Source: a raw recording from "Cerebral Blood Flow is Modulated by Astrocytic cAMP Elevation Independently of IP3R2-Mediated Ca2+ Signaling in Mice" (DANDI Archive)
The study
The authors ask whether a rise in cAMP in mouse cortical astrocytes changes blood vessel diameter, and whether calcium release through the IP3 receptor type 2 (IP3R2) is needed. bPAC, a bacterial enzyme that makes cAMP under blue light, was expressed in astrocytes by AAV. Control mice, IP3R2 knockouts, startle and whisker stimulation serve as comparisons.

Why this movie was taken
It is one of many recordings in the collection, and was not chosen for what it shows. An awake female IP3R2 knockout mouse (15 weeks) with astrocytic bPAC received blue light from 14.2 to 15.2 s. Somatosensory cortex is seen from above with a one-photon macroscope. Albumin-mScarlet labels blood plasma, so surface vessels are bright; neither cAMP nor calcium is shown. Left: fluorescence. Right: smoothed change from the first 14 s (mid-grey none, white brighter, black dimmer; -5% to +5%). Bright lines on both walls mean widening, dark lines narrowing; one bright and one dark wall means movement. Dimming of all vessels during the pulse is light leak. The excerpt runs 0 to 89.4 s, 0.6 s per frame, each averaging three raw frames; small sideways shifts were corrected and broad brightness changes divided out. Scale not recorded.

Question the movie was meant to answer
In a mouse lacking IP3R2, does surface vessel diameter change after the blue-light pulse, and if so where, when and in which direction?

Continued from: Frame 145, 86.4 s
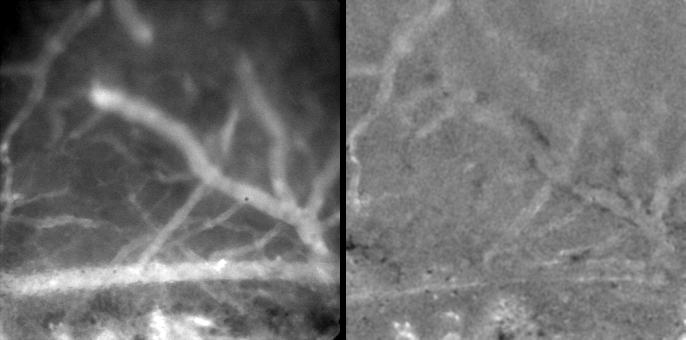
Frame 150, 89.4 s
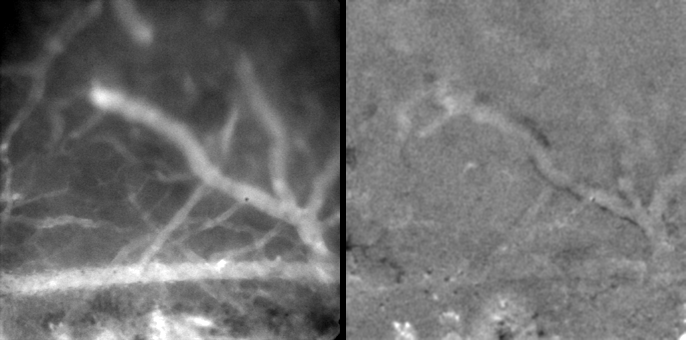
The likely arterioles regain tone quickly and end the recording close to rest, about 75 s after light onset. The slim far vessel loses most of its widening by 87.6 s, stays weakly bright at 88.2 to 88.8 s and is lost at 89.4 s. The trunk's edges and the oblique branch fade with it, so this was another passing cycle.

The thick vein and its tributaries strengthen at 89.4 s as the arterioles rest, as they did near 71 and 82.8 s. This repeated alternation suggests that arteriolar tone and venous plasma content are linked, possibly through changing flow. The vein's core is bright but short stretches of wall stay dark on opposite sides, so displacement or refocusing fits better than widening.

Across the recording, the arterioles widened within 1 to 2 s of the pulse and stayed above their earlier calibre on average for about 45 s, with quick dips. They reached rest for a second or two near 62 s and again near 71 s, between further peaks. Astrocytic cAMP acting without IP3R2, arousal or the light itself could explain the early part. The later swings look more like vasomotion or arousal, and one trial cannot separate these causes.

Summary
Pial arterioles set cortical blood supply through smooth muscle tone, while veins drain the tissue and mostly follow passively. Here blue light should have raised cAMP in astrocytes lacking IP3R2, although cAMP was not measured. Before the pulse the likely arterioles (the oblique branch and its fork, the slim far vessel and the short branch) fluctuated weakly about rest, and dimming at 14.4 s was light leak. From 15.6 s they widened together, the trunk more weakly, and stayed above their earlier calibre on average until about 60 s. Quick dips, as at 20.4, 24.0 and 51.0 s, lasted a frame or two. Slower swings peaked near 18, 34, 40, 49, 57, 66, 76 and 86 s, the strongest at 66.0 s, when the trunk widened clearly along both walls. Calibre returned to rest over several frames near 62 and 71 s and was close to it at 89.4 s. The thick vein did not widen.

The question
The movie answers most of this. After the pulse the change is widening, in the arterioles and not the thick vein. It begins about 1.4 s after light onset and averages about 5% in the oblique branch and 2 to 3% in the trunk over the first five seconds. Weak widening persists for about 45 s. At 66.0 s the oblique branch is 11 to 15% wider and the trunk about 8%. No clear, lasting constriction follows.

The early widening is probably locked to the light: arterioles in four recordings from other mice, three knockout and one wild-type, also widen within about 3 s of the pulse, although a second recording from this mouse shows no clear early rise. If so, it does not need IP3R2. Whether astrocytic cAMP causes it is unresolved. Blue light alone relaxes arteriolar smooth muscle in mice without opsins (PMC5290324), and the flash may startle the mouse. The 14 s baseline is also short, with weak swings of its own. Light given to mice without bPAC is the missing control.

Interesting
1. A raised level beneath cycling. Nearly every frame from 15.6 to 59.4 s lies above the pre-pulse average, while slower peaks come irregularly, mostly 5 to 10 s apart. In neurons a bPAC cAMP signal halves in about 10 s (PMC8522238), so peaks at 66 s and later suit vasomotion or arousal better. I am fairly confident of the early raised level, but not of its cause. Light without bPAC, with pupil and movement tracking, would test this.

2. A flicker shared by arterioles. From frame to frame, separate arterioles and the trunk's walls brighten and fade together, before and after the pulse, while the thick vein tends to do the opposite. Pulsation or breathing sampled too slowly could cause it, and it suggests that the trunk is an artery. Confidence is high for the pattern and low for the cause, since focus could contribute. Faster imaging with an electrocardiogram would settle it.

3. Travelling plasma patches. A bright patch moved round a curved tributary toward the thick vein at 71.4 to 73.8 s and another at 82.8 to 84.6 s, both while arterioles were near a low point or just recovering. They are probably slow, plasma-rich blood. Confidence is moderate, from two events. Faster imaging with labelled red cells would show whether cells are sparse there.

